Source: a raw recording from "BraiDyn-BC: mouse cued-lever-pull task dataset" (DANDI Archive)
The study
25 water-restricted, head-fixed mice were imaged across the dorsal cortex over 15 sessions while learning to pull a lever with the right forelimb within 1 s of a tone and hold it for a water drop. The collection was made to relate cortex-wide activity to movement and learning.

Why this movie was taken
It is one of many task recordings, not chosen for its content. Male mouse VG1-GC#48 (VGluT1-Cre::Ai162, 187 days old), awake, training day 10; 20 of 254 trials rewarded that session. GCaMP6s in excitatory neurons is imaged through the intact skull and reports population calcium, not single cells. Olfactory bulbs at top, visual cortex at bottom, left hemisphere on the left. Left panel: blue-excited fluorescence. Right panel: blue minus violet dF/F against each pixel's 25th percentile in the clip, -4.5% (black) to +27.4% (white); some blood-flow signal may remain on vessels. 59.4 s excerpt, 199 frames about 0.3 s apart, each averaging 9 raw frames, so faster changes are blurred. No scale. Tones (0.2 s): 32.1 s (successful pull; water 32.4 s); 0.1, 3.9, 25.7, 44.0, 48.3, 58.2 s (pull too short); 10.3, 15.1, 38.3 s (missed). Pulls and licks also occur outside these trials.

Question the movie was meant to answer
Where and when does cortical activity change, if at all, around tones, pulls, licking, water and body movement?

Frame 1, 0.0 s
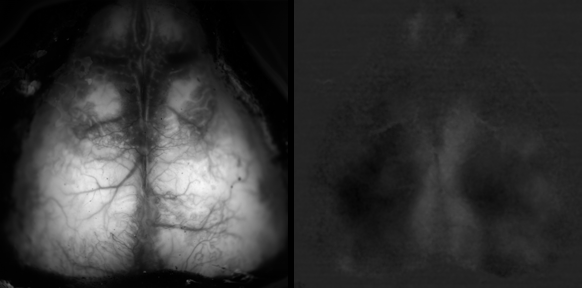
The excitatory neurons of the dorsal cortex form linked maps in both hemispheres: frontal motor areas behind the olfactory bulbs, somatosensory cortex laterally, retrosplenial cortex along the posterior midline, and visual cortex behind. When these neurons spike, calcium enters and GCaMP6s brightens, then fades over roughly a second, so each pixel reports a blurred sum over many cell bodies and their processes. In other work, forelimb movement, licking and whisking engage motor and somatosensory areas, often on both sides, through thalamic input and callosal connections. Here a thirsty mouse must convert a tone into a held right-forelimb pull, which should draw especially on left motor cortex, but at 20 rewards in 254 trials its performance is still poor.

At this moment the cortex is fairly quiet and unevenly so. Retrosplenial cortex on both sides sits modestly above its low reference level, continuing forward into medial frontal cortex more clearly on the right, while lateral parietal and somatosensory cortex in both hemispheres lies at or below it. This probably reflects an ongoing internal or postural state. The first tone comes at 0.1 s and may fall within this averaged frame, but one frame cannot show a response to it.

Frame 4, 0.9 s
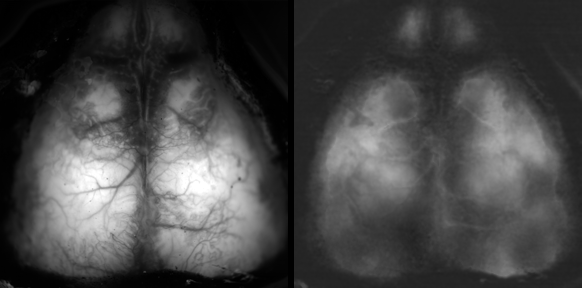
Excitatory neurons across much of both hemispheres become active together within a second of the 0.1 s tone, during a trial in which the mouse pulls but releases too early. GCaMP6s rises faintly in anterolateral cortex by 0.3 s, then strongly through lateral frontal motor and sensorimotor cortex, and in more posterior somatosensory cortex. It is still climbing at 0.9 s, and the olfactory bulbs rise too, possibly with sniffing. A left sensorimotor patch is among the strongest, at about 15% above reference, but the right side is nearly as active. The lever and lick records both begin at 0.3 s, so forelimb and mouth signals, and probably arousal, are combined here; such movements recruit cortex bilaterally in other work. Tone, pull and licking fall within one or two averaged frames and cannot be separated.

Retrosplenial cortex, relatively raised before, now lags behind the lateral areas. The sharp midline and branching signal that peaks at 0.6 s and fades by 0.9 s follows the venous sinus and its tributaries, so it is probably uncorrected blood or brain-motion signal.

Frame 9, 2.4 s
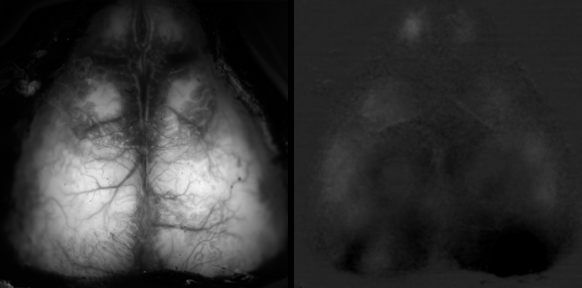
The movement-related activation peaks and then shuts down across the dorsal cortex, falling from its maximum near 1.2 s almost to reference by 2.4 s. GCaMP6s needs time to release calcium, so excitatory spiking probably dropped earlier, around 1.3 s, when the recorded lick contacts stop; the pull itself registered only at 0.3 s.

The areas do not fade together. The paired medial sensorimotor patches, probably limb and trunk cortex, weaken clearly by 1.5 s, most on the right, while lateral somatosensory and frontolateral cortex stay raised through about 2.1 s. Because licking outlasted the pull by about a second, this probably reflects mouth and face signals outlasting the limb movement. The olfactory bulbs peak later, near 1.5 s, and the left still glows at 2.4 s, consistent with continued sniffing.

Retrosplenial and visual cortex sink below reference, the right from 1.8 s and the left by 2.1 s, deepest in right visual cortex, which reaches the bottom of the display range by 2.4 s. This could be real suppression, but a delayed blood-volume rise imperfectly removed by the violet correction could also produce it.

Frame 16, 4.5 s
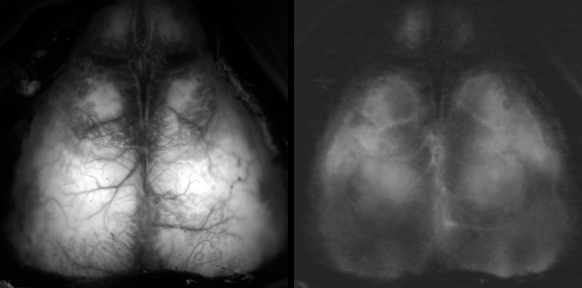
The second tone, at 3.9 s, is followed by another bilateral activation as the mouse again pulls too briefly, with lever and lick contacts from 4.0 s. Excitatory populations rise by 4.2 s, and by 4.5 s GCaMP6s is concentrated in frontolateral cortex and the paired sensorimotor patches, the left patch slightly brighter. Repeating the first trial's pattern, this fits a stereotyped pull with licking, though tone and movement still cannot be separated. The vessel-shaped midline signal again leads, peaking at 4.2 s and weakening by 4.5 s. The registered image does not slide sideways then, and other work finds a fast early loss of blood from the large draining veins at locomotion onset (PMC11931294), so emptying veins are a likelier source than sideways brain motion. The signal masks retrosplenial activity.

Between trials the cortex was not uniformly silent. At 3.0 s paired medial frontal and posterolateral visual areas brightened together, then faded by 3.6 s. Body movement was then very low, so this is perhaps spontaneous activity in connected visual-frontal circuits, or an eye movement. By 3.9 s retrosplenial cortex stood slightly above the suppressed sensorimotor areas, resembling the state at 0 s.

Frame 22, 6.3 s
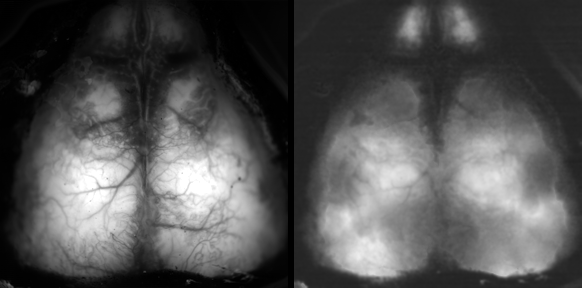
Excitatory activity does not shut down after this failed pull as it did after the first; it shifts backward and spreads. The paired sensorimotor patches sharpen by 4.8 s and keep brightening to 6.3 s, while frontolateral cortex dims after about 5.4 s. A lateral somatosensory zone, clearest on the right, is left comparatively dark. From 5.4 s posterolateral cortex joins, then visual cortex, steepest after 5.7 s and strongest on the left, with retrosplenial cortex lagging. Both olfactory bulbs climb throughout, consistent with vigorous sniffing.

At 2.4 s after the tone, when the first response was almost over, this one is still growing. The lever record shows why: a second, uncued bout of pulling begins at 5.4 s and runs through this moment, and body movement is well above the session average. The late growth therefore probably reflects renewed limb and trunk movement with rising arousal, rather than the tone or the first brief pull. In other work, arousal and locomotion raise visual cortex activity, though eye movement could contribute. The midline vessel signal is gone by 4.8 s, too brief to be retrosplenial GCaMP6s decay, and it does not return with the second bout of pulling.

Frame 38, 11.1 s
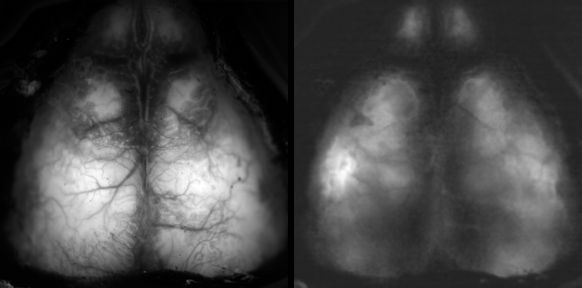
The cortex moves from a posterior, whole-body pattern to a lateral, probably face-related one. Visual and posterolateral populations peak at 6.9 to 7.2 s, left visual cortex at about 27% above reference, as the olfactory bulbs peak and recorded body movement is at its highest. Visual GCaMP6s then drops steeply by 7.8 s, so spiking there must have fallen abruptly. The right medial sensorimotor patch fades while a compact left core persists; pulling had ended by 6.5 s, so this is perhaps residual right-limb or postural input.

From about 8.4 s lateral somatosensory cortex, partly dark at 6.3 s, takes over with frontolateral cortex. The left side reaches a plateau from 8.7 s and is still bright at 11.1 s. Its position suits whisker or mouth cortex, but lick contacts occur only from 7.1 to 8.1 s and again from 10.5 s, so whisking or jaw movement without spout contact is a better guess for the plateau between them. Visual cortex brightens again from 9.9 s, before the tone.

The 10.3 s tone, a miss, is followed by licking from 10.5 s but no pull, and brings no broad surge by 11.1 s. This favours movement over sound as the source of the earlier activations, although lateral cortex was already active here.

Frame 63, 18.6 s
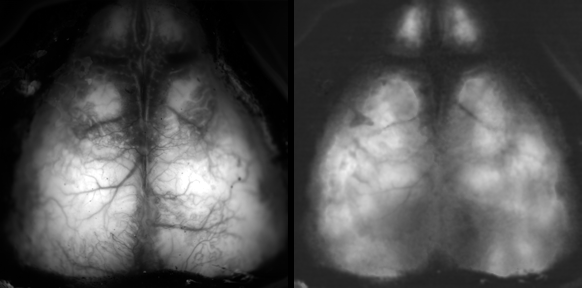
The cortex passes through a lull, a frontal and lateral rise after the missed 15.1 s tone, and then a self-initiated pull. The mouse licks throughout, without pulling until 18.0 s. The left lateral somatosensory focus dims by 12.3 s, and visual and posterolateral populations brighten with no tone near, first on the right at 12.9 s and then on both sides at 13.5 s. By 15.0 s GCaMP6s has dropped widely, least in lateral somatosensory cortex, as body movement falls below the session average.

The decline continues to 15.6 s, past the tone, while right and then left visual cortex brighten. From 15.9 s frontolateral and lateral somatosensory populations climb, and by 16.5 s they reach about 12 to 20% above reference, as strong there as in the first pull trial, but the medial sensorimotor patches stay weak. Starting 0.8 s after the tone, later than the rises in pull trials, this probably reflects licking or whisking, though a tone contribution is possible. The olfactory bulbs are uneven, the right still near reference, and both are strong by 17.4 s.

By 18.6 s both medial sensorimotor areas are bright as well, while retrosplenial cortex stays low. This follows the recorded uncued pull at 18.0 s, so it reflects self-initiated limb movement, not a delayed auditory response.

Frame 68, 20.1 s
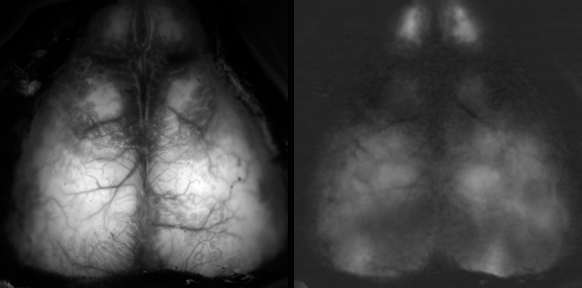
The active state around the uncued 18.0 s pull collapses from front to back. Frontolateral populations are already dimming by 18.9 s, while GCaMP6s still climbs in posterolateral and then visual cortex, which peaks around 19.2 s, slightly stronger on the left. As after the 3.9 s trial, sensorimotor activation is followed by visual activation. The pull registered only at 18.0 s and licking stopped at 18.3 s, yet recorded body movement stays above average, so this late phase may be movement-linked arousal or eye movement reaching visual areas.

From 19.5 s nearly all areas fade together, with a steep step between 19.8 and 20.1 s that leaves frontal cortex near reference. Excitatory spiking probably fell across the cortex as the movement ended. A blood-volume change may deepen the step, since GCaMP6s clears slowly.

The medial sensorimotor patches outlast their surroundings, now brighter on the right, perhaps from lingering left-limb or trunk input. Small visual foci also persist. The olfactory bulbs fade by only about a third and stay bright, so sniffing may continue, and their persistence argues against a simple loss of illumination.

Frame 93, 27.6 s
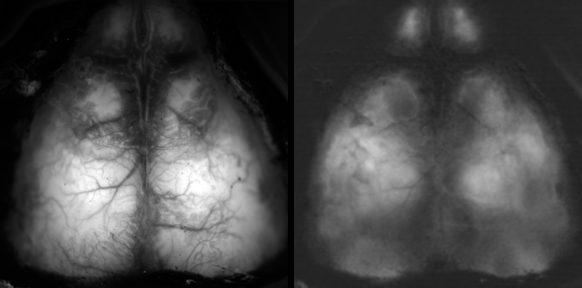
The cortex passes through another self-initiated active state, falls nearly silent, then activates again with the failed pull after the 25.7 s tone. With no tone near, the mouse pulls and licks from 20.9 to about 22.2 s; excitatory populations re-engage broadly by 21.3 s, and both medial sensorimotor patches and visual cortex are bright at 22.5 s. By 24.0 s frontolateral cortex is slightly below reference while the medial patches linger. At 25.2 s even the olfactory bulbs are near reference and body movement is minimal, so sniffing and arousal have probably waned too.

From this quiet baseline, GCaMP6s rises broadly at 26.1 s, after licking begins at 25.9 s and as pulling begins at 26.3 s, and stays high through 27.6 s. The left side has a focus lateral to its medial patch, near 20% above reference at 27.3 s, possibly forelimb cortex driving or sensing the right-limb pull, whereas the right side is dominated by its medial patch. Visual cortex stays weaker, and the bulbs recover later. The missed tones brought no comparable medial sensorimotor response, again favouring movement. Midline vessel signal appears faintly at 21.3 s and strongly at 26.1 s, so it accompanies movement or lick onset even without a tone.

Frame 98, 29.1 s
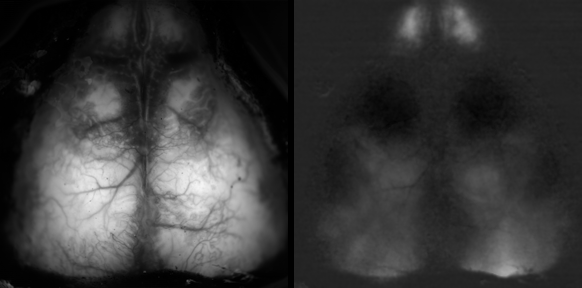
The response accompanying the failed pull shuts down from front to back, the same order as the self-initiated state that ended near 20 s. Frontal motor populations dim first, clearly by 28.2 s, just as the recorded pulling ends at 28.1 s, while visual cortex on both sides brightens through about 28.5 s, slightly more on the right. The left sensorimotor focus near probable forelimb cortex then fades toward its surroundings, as expected once the right limb stops pulling.

Nearly all areas then drop steeply between 28.5 and 29.1 s. Frontal cortex sinks well below reference on both sides and lateral somatosensory cortex to about reference or slightly below, leaving weak medial sensorimotor patches and a posterior right visual focus. Spiking probably fell across the cortex as movement stopped. The frontal undershoot could be real suppression, but a delayed blood-volume rise may deepen it. The olfactory bulbs lose only about a quarter of their signal, so sniffing may continue, and a global loss of light cannot explain the drop.

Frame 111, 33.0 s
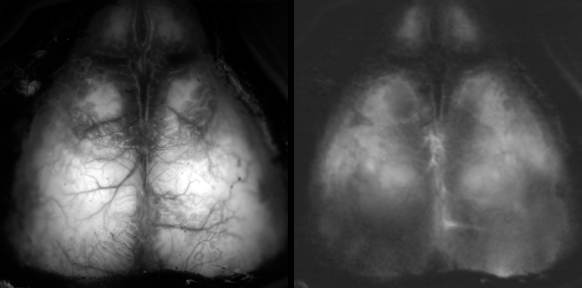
The cortex falls almost silent, then activates broadly with the rewarded pull. By 29.7 s mainly posterior medial visual foci remain, and by 31.2 s these have mostly faded, the olfactory bulbs are below reference and recorded body movement is almost zero, so sniffing and arousal have probably waned. From 31.5 s both medial sensorimotor patches brighten faintly, and by 31.8 to 32.1 s retrosplenial bands and medial frontal cortex rise beside a dark sinus. This starts before the 32.1 s tone and without measurable body movement, so it is neither a tone response nor clearly a movement response; it may be an internal or preparatory state.

By 32.4 s, as water arrives and just after pulling and licking begin at 32.2 to 32.3 s, excitatory populations have risen across frontal and sensorimotor cortex on both sides. By 33.0 s GCaMP6s is far higher in frontolateral and lateral somatosensory cortex and in the medial patches, with a small left focus beside its patch, near probable forelimb cortex. Licking probably adds to this lateral activity, but the failed pulls gave a similar pattern, so no reward signal can be isolated. Visual cortex lags and the bulbs recover by 33.0 s. The midline vessel signal again accompanies onset, masking retrosplenial activity.

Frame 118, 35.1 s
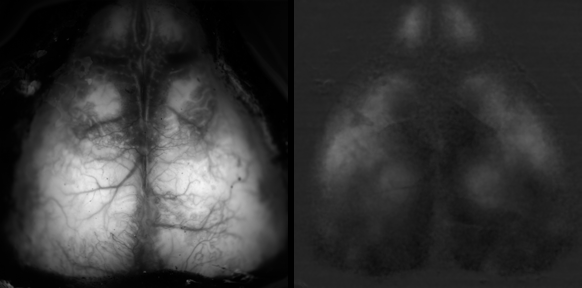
The response accompanying the rewarded pull peaks around 33.0 s, then contracts to lateral face-related cortex. Frontal populations dim first, already by 33.3 s, while both medial sensorimotor patches hold near 13 to 14% above reference through 33.9 s, slightly longer on the right. The small left focus near probable forelimb cortex is lost by 34.2 s, as expected with the recorded pull ending at 33.7 s. The steepest fall comes between 34.5 and 34.8 s, as lick contacts stop.

At 35.1 s GCaMP6s remains raised mainly in frontolateral and lateral somatosensory cortex on both sides, with faint medial patches. Licking outlasted the pull by 0.8 s, so this lateral remnant fits fading mouth and face signals, but lateral activity also outlasted the first failed pull, so it is not specific to reward. The bulbs remain raised but are fading. Visual cortex sinks below reference, without the late surge seen after the 25.7 s trial.

The midline vessel signal flares again at 34.2 s, between the end of the pull and the end of licking, so it is not tied to movement onset alone; lever release or a postural shift could also alter venous blood.

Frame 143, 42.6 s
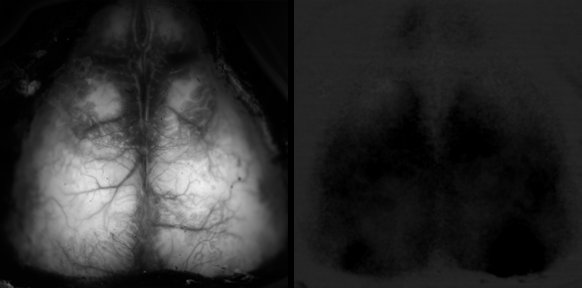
The cortex alternates between brief active bouts and near silence, and the missed 38.3 s tone falls close to one of the silences. By 36.3 s the lateral, probably lick-related activity has gone, leaving compact medial sensorimotor patches and weak posterolateral visual foci, perhaps from limb or postural input. By 37.2 s, before the tone, excitatory populations re-engage across sensorimotor, frontal and visual cortex, just after lick contacts at 36.8 to 37.0 s and without a pull, so licking alone can accompany a weaker form of this pattern.

Frontal cortex is already below reference at 38.1 s, before the tone. Only a brief left visual focus shows at 38.4 s, and by 39.0 s GCaMP6s is below reference almost everywhere, with no sign of a broad tone response. Body movement is very low, so the mouse may have been disengaged.

The broad rise at 40.2 s comes nearly 2 s after the tone and coincides with a recorded pull and licking at 40.1 s, so it reflects late or self-initiated movement; sharp vessel signal again masks retrosplenial cortex. By 41.4 s activity has narrowed to lateral somatosensory cortex while the bulbs are raised, fitting whisking and sniffing. By 42.6 s both have faded. Right visual cortex is deepest below reference, through suppression or residual blood signal.

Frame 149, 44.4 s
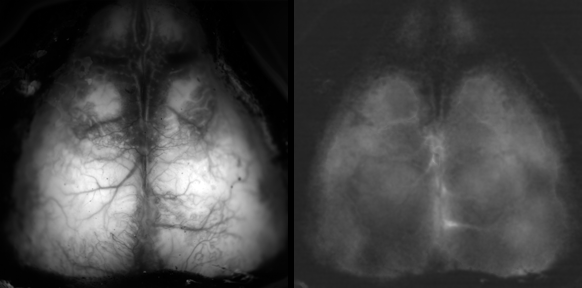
The excitatory network leaves near silence through its medial and posterior areas first, and movement-related areas follow with the pull that is too short. A faint frontolateral rise at 43.2 s is gone by 43.5 s, when a small focus appears in posterior right visual cortex, before the 44.0 s tone and with almost no body movement. At 43.8 s this focus spreads and a right medial frontal band brightens. That averaged frame may just include the tone, so the trigger is uncertain.

By 44.1 s GCaMP6s is raised in retrosplenial cortex and posterolateral visual areas on both sides, while the medial sensorimotor patches remain comparatively dark. These areas are interconnected in other work, and part of the pattern was already there at 43.8 s, so a spontaneous or preparatory state is possible. However, this frame follows the tone by only 0.1 s and overlaps the recorded onset of pulling and licking at 44.1 s, so tone and movement may contribute. The diffuse retrosplenial rise suggests some real neuronal activity beside the sharp vessel signal.

At 44.4 s frontolateral, lateral somatosensory and sensorimotor populations join and the bulbs recover, fitting pull, licking and sniffing.

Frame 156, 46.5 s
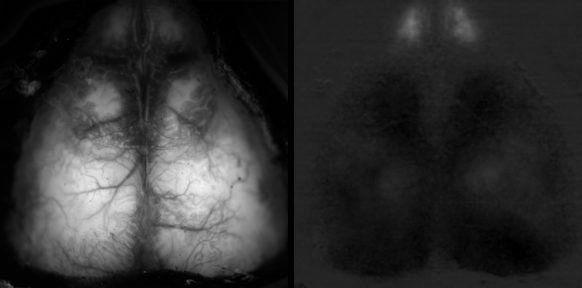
The response accompanying the failed pull peaks, then shuts down from frontal and medial cortex outward. Frontolateral and lateral somatosensory populations are strongest at 45.0 s, as the recorded pulling and licking end, and frontal cortex is clearly dimmer by 45.6 s. The medial sensorimotor patches are then still strong, more on the right, and visual cortex is at its brightest, repeating the front-to-back order of earlier bouts.

By 45.9 s medial frontal and retrosplenial cortex have dropped out, and a steep fall follows by 46.2 s. At 46.5 s the medial patches stand out only faintly, at about reference, with frontal motor and right visual cortex well below it. Spiking probably stopped after movement ended, with suppression or residual blood volume deepening the undershoot. The bulbs peak near 45.9 s and stay raised, consistent with continued sniffing.

The sharp midline signal drops out by 44.7 s and flickers back at 45.0 s, which fits venous blood better than GCaMP6s. The diffuse retrosplenial signal fades with it, so how much of the 44.1 s rise was neuronal stays open.

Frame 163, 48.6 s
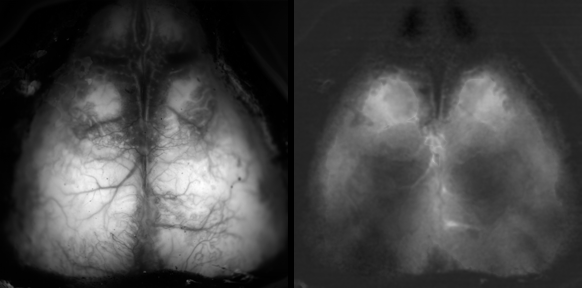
The excitatory network leaves near silence through visual cortex, then a distributed pre-tone state, before the failed-pull response begins. Right visual cortex, deepest below reference at 46.8 s, lights up at its posterior edge by 47.1 s and across much of its area by 47.4 s, while the left stays dark. This resembles the focus at 43.5 s and is probably a spontaneous wave of quiet wakefulness, though an eye movement or visual input is possible.

By 48.0 s, before the 48.3 s tone, paired frontal, lateral somatosensory and visual foci are raised, with right visual activity forming a ring around a dimmer centre. Retrosplenial bands rise by 48.3 s without sharp vessel signal, which supports real neuronal activity there. The medial sensorimotor patches and olfactory bulbs remain low and no pull or lick is recorded yet, arguing against vigorous movement or sniffing.

By 48.6 s, GCaMP6s jumps across frontal and lateral somatosensory cortex, to about 16% above reference frontally. The lever record begins at 48.5 s and licking at 48.6 s, so movement is the likely driver, although the tone is only 0.3 s earlier. The medial patches lag, the bulbs stay below reference, and vessel signal again overlies the midline.

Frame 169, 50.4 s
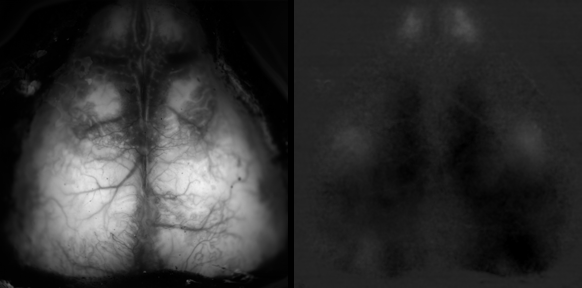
The response accompanying this failed pull narrows from the midline outward, leaving lateral, probably face-related cortex active longest. By 48.9 to 49.2 s GCaMP6s is high in frontolateral and lateral somatosensory populations, while the medial sensorimotor areas rise only diffusely, to about 7%, without the strong patches of earlier pulls. The pull is short, 48.5 to 49.0 s, and recorded body movement is only average, so limb and trunk movement was probably smaller, with licking, recorded until 49.4 s, and perhaps whisking dominating. Medial frontal and sensorimotor cortex fade by 49.5 s, and the lateral band drops steeply between 49.8 and 50.1 s, leaving faint lateral foci at 50.4 s.

No broad visual surge follows, so the front-to-back order of other bouts is not obligatory; only a small posterior right visual focus brightens, then fades by about 50.1 s. Because no water came, this lateral persistence further weakens any link to reward. The olfactory bulbs recover by 49.2 s and outlast most of cortex, consistent with sniffing. Right visual cortex ends deepest below reference, through suppression or residual blood signal.

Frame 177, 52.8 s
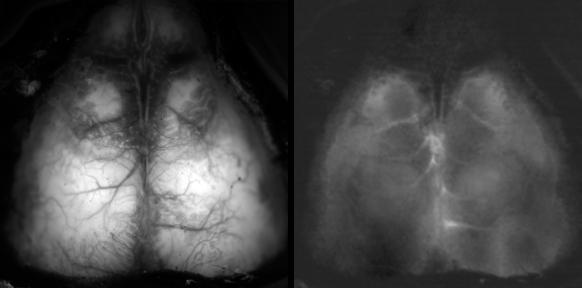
The excitatory network passes through a quiet midline state, then re-engages movement-related cortex with no tone near. After faint retrosplenial bands at 50.7 s and near silence at 51.3 s, retrosplenial and medial frontal populations rise together on both sides by 51.6 s and strengthen to 51.9 s, to about 5 to 7% above reference. Sensorimotor cortex stays dark, the olfactory bulbs are below reference and recorded body movement is near zero. These midline areas are strongly interconnected and co-active in quiet wakefulness in other work, so this is probably an internally generated state, perhaps preparatory. The sinus stays dark between the bright bands, which favours neuronal activity over blood signal, although their loss of two thirds of the signal by 52.2 s is fast for GCaMP6s alone.

By 52.5 s frontolateral cortex rises, and by 52.8 s GCaMP6s jumps broadly, with a weak right medial sensorimotor patch. The lever record shows an uncued pull at 52.6 s and licking from 52.7 s, so a self-initiated movement starts here. The bulbs lag, and vessel signal again masks the midline.

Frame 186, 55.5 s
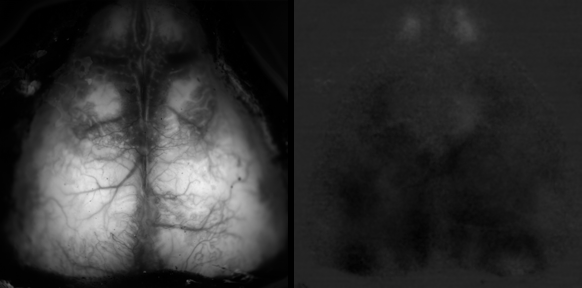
The excitatory network runs through a full movement bout with no tone near, then falls almost silent. By 53.4 s GCaMP6s is high in frontolateral, lateral somatosensory and both medial sensorimotor areas, and it is strongest around 53.7 to 54.0 s. The left side then has bright foci just lateral to its medial patch, near probable forelimb cortex, at about 21% against 16% on the right, where the patch is smoother. This resembles the 25.7 s failed pull, and the lever record confirms uncued pulling at 52.6 s and again from 53.7 to 54.3 s, with licking until 53.8 s. The tone is therefore not needed for this pattern. Retrosplenial cortex stays lower, and a posterior right visual focus lights up without a left match, perhaps from eye movement or visual input.

Frontal populations dim first, clearly by 54.6 s, just after the pulling ends, when left posterolateral visual cortex is modestly raised. Nearly all areas then drop steeply by 55.2 s, and most lie below reference at 55.5 s, apart from a faint medial frontal remnant, more on the right. The olfactory bulbs recover by 53.4 s and fade last, consistent with sniffing that outlasts movement.

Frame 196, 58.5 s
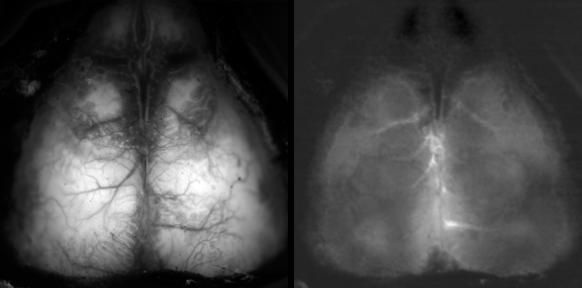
The excitatory network leaves near silence through a large visual event, then a midline state that precedes the failed pull. At 55.8 s, within one frame and with no tone, pull or lick recorded, visual and posterolateral populations brighten strongly on both sides, to about 22% above reference on the right, with medial frontal bands, while sensorimotor cortex stays dark. It holds at 56.1 s and falls steeply by 56.4 s. This bilateral visual-frontal pairing, also seen faintly at 3.0 s, suggests a synchronized spontaneous event, an eye movement or visual input. By 57.0 s visual GCaMP6s is below reference, most deeply where it had just been active, so local suppression or a delayed blood-volume rise probably adds to calcium clearance.

At 57.9 s, just before the 58.2 s tone, retrosplenial and medial frontal populations rise together beside a dark sinus while body movement is near zero, repeating the 51.6 s state and favouring neuronal activity. By 58.5 s frontolateral and lateral somatosensory cortex join, just after licking and pulling begin at 58.3 to 58.4 s, though the tone overlaps and vessel signal covers the midline. The olfactory bulbs remain below reference, so their recovery again lags cortex.

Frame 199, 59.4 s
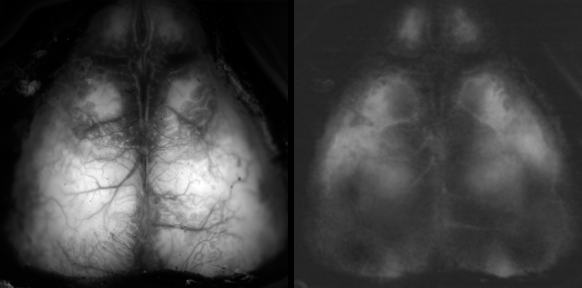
The failed pull's response shifts from the midline to movement- and face-related cortex. Retrosplenial activity and the overlying vessel signal fade together from 58.8 s, while frontolateral and lateral somatosensory populations brighten on both sides to 59.1 s. The paired medial sensorimotor areas emerge by 58.8 s, sharpen by 59.1 s and soften by 59.4 s, as the lateral band stays strong, fitting the single recorded pull at 58.4 s with licking until 59.3 s. The left shows no clear forelimb advantage. Small posterior visual foci appear, stronger on the right, while a patch of left visual cortex turns dark. The olfactory bulbs go from about reference at 58.8 s to bright by 59.4 s, probably through renewed sniffing.

The clip ends before this response shuts down. Across it, broad bilateral activation accompanied every recorded pull, cued or not. Two missed tones, at 10.3 and 38.3 s, brought no surge; the third, at 15.1 s, was followed during continuous licking by a strong frontal and lateral rise without the medial sensorimotor patches. Movement, licking and arousal therefore probably dominate, although pull trials cannot exclude a tone contribution, and one reward cannot isolate a water response.

